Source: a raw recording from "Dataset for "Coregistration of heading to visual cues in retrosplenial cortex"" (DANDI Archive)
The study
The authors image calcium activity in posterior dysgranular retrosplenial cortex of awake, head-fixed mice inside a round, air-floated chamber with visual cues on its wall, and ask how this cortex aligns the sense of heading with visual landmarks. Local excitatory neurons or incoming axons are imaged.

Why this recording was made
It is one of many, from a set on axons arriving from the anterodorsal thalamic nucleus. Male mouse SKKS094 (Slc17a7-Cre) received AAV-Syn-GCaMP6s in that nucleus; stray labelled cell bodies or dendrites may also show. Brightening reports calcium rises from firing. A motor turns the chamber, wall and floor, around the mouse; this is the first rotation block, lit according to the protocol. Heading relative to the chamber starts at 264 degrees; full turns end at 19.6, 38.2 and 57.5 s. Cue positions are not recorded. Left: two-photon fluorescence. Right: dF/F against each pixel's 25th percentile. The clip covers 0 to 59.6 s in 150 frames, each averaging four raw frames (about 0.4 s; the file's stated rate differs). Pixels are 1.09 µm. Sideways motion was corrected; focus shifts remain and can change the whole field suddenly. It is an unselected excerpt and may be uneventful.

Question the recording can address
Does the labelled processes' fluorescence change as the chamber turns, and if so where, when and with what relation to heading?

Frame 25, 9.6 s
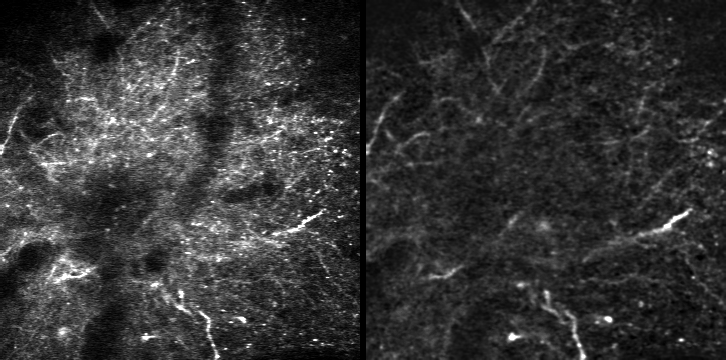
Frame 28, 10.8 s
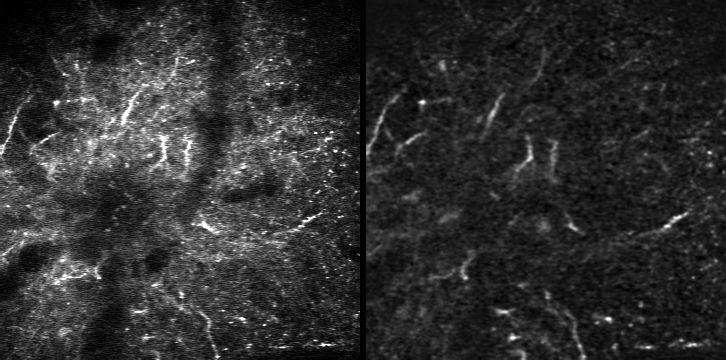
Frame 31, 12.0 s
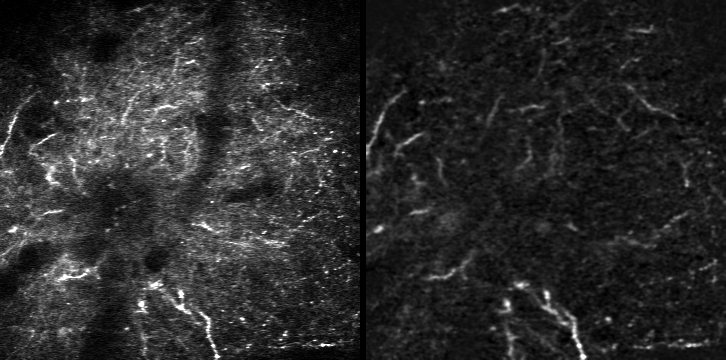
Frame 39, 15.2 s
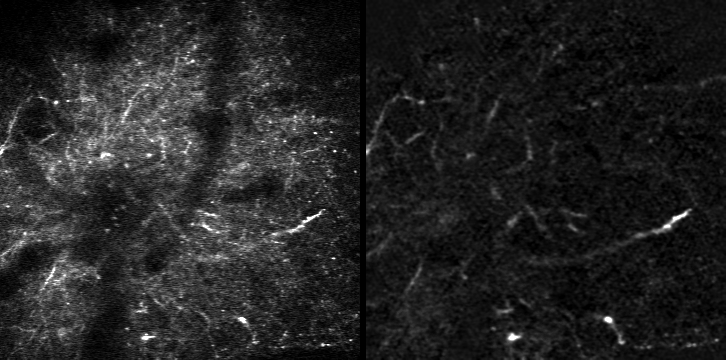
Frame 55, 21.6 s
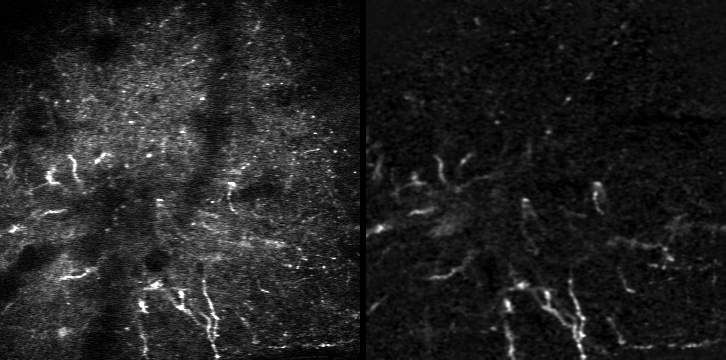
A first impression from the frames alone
Two separated processes flanking a vessel light up together in six sampled episodes, as one neuron or a stable pair would. Seen in frames: the angled process is bright with the knobbed branch at 9.6, 12.0, 21.6, 26.0, 45.6 and 54.4 s, and both are dimmer at 47.6 s. The curved edge process is also bright at 12.0 and 13.6 s and again at 54.4 s. The notes mention this partnership only for the 12.0 and 45.6 s events. Established: apical tuft branches of one neuron usually brighten together. Inference: these are probably limbs of one cell, joined outside the plane, whose bursts span about 45 s and fall at scattered headings. Recurrence of the same shapes also makes them a good internal check on depth.

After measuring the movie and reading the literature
Separated branches that flash together, probably one neuron
Two separated groups of thin branches either side of a blood vessel brightened together in all 13 flashes counted across two films of the same spot in one mouse, as expected if they are arms of one nerve cell, although the join between them was not seen.

First, what is not shown. No connection between the branches was traced: a path-tracing test did not clearly beat its nulls, and no volume stack or full-rate recording was available. One cell is therefore an inference.

A neuron's branches often leave and re-enter a thin optical slice, so one cell can look like several unconnected twigs flashing together. Here the knobbed branch and the angled process across the vessel shadow, 139 µm apart centre to centre, correlate at 0.96 with local background removed, against at most 0.20 for time-shifted copies. They and a second knob rise together in 6 of 6 events, each above its own largest event-free fluctuation. None of 17 other segments exceeds 0.52 with the angled process, and a branch touching the knobbed one fires independently.

A second recording of the same field in the same mouse gave the same grouping: r = 0.90, and 7 of 7 further events shared. That makes 13 of 13, in one ensemble of one mouse. A third, horizontal process, missed by the first reader, follows in 5 of 6 and 7 of 7 events; its extra rise at 50 s in the second movie is explained by another arbor crossing it. The curved edge process is not a stable partner (r = 0.26).

Several results went against the simple reading. A strict peak detector missed two of the six events in the angled process. Quiet-frame correlations were weak (0.30 and 0.09). Amplitude ratios fell from about 0.8 to 0.55 in the two events riding on earlier decays. Parts of the horizontal process fit poorly in the main movie.

Processing is an unlikely cause. Four-frame averaging hides order below 0.4 s and could make nearly synchronous cells look simultaneous, but would not create shared events between selected shapes. The analysis used the fluorescence panel, not the change panel; saturation was 1-4%, and background at the angled process did not follow the events. The one-minute excerpts limit the event count.

One cell is likely (about 85%); dendrite rather than axon is less certain (about 75%, from shape). Events fall at scattered headings (p about 0.48). A nominal heading effect in the second movie (p = 0.03) did not repeat across turns.

This is a known kind of event: sibling tuft branches in visual cortex correlate at 0.92 (PMC6974354), and retrosplenial dendrite work merges such pieces (PMC11893454). The source paper keeps one of any axon regions above r = 0.5. What remains is a caution that bright trees, probably dendritic, can appear in a thalamic-axon field.

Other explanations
1. Separate neurons in a stable synchronous pair: about 10%. For: correlation cannot prove one membrane; amplitude ratios differ between events. Against: 13 of 13 K-N-A events shared in two recordings; touching B2 fires independently. Not excluded without a stack.
2. Branches of one axon, thalamic or other: about 25% as the identity of the process, compatible with one cell. For: virus was placed in the anterodorsal nucleus. Against, inferred: thick knobbed shafts unlike the fine puncta.
3. Focus shift, motion or light spread: under 2%. Against: background r = -0.02, asynchronous neighbours, decaying rises. Background r is 0.22 in 697, too small to give 0.90 after subtraction.
4. H is a different cell: not excluded. Its 50 s event in 697 is explained by a crossing arbor: piece H3 steps +48 while H1, H2, H4 and H5 step +3, +10, -12 and -1. Its end pieces H1 and H5 follow K poorly in main (0.45, -0.15) but well in 697 (0.75, 0.79).

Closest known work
Nearest: PMC6974354 (opened, passages). GCaMP6 in single layer 5 tufts of mouse visual cortex, sibling branches r = 0.92. Same: separated coactive branches. Differs: identity proved by sparse labelling and z-stacks; visual cortex.
PMC11893454 (opened, passages): mouse retrosplenial apical dendrites, highly correlated ROIs merged as one dendrite. Same area and inference; different task and labelling.
PMC11677229 (opened, passages): barrel cortex tufts segmented by correlated pixels, over 100 µm. Same kind, different area.
PMC12121936 (opened, passages): method for grouping distant ROIs of one axon or dendrite, threshold r = 0.8.
PMC10082791 (source, opened, passages): removes correlated duplicates.
Left as new: only this individual example in a thalamic-axon recording.

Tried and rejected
Curved edge process as a limb: r = 0.26. In-plane trunk by path tracing: not shown. Heading tuning: nominal p = 0.03 in 697, not repeatable across turns. Lone H event: crossing arbor. Strict peak detector in 697: 2 of 6 A events (1.2 and 10.4 s) had no K partner; 1.2 s sits at the movie's start where the detector cannot mark K's peak, and K rises 12.7 and 6.1 noise units there against a null maximum of 3.9. Automatic segmentation missed K, N and A in main, so its group counts are only rough. K's lower extension fits K at 0.87 in 697 but 0.65 in main.

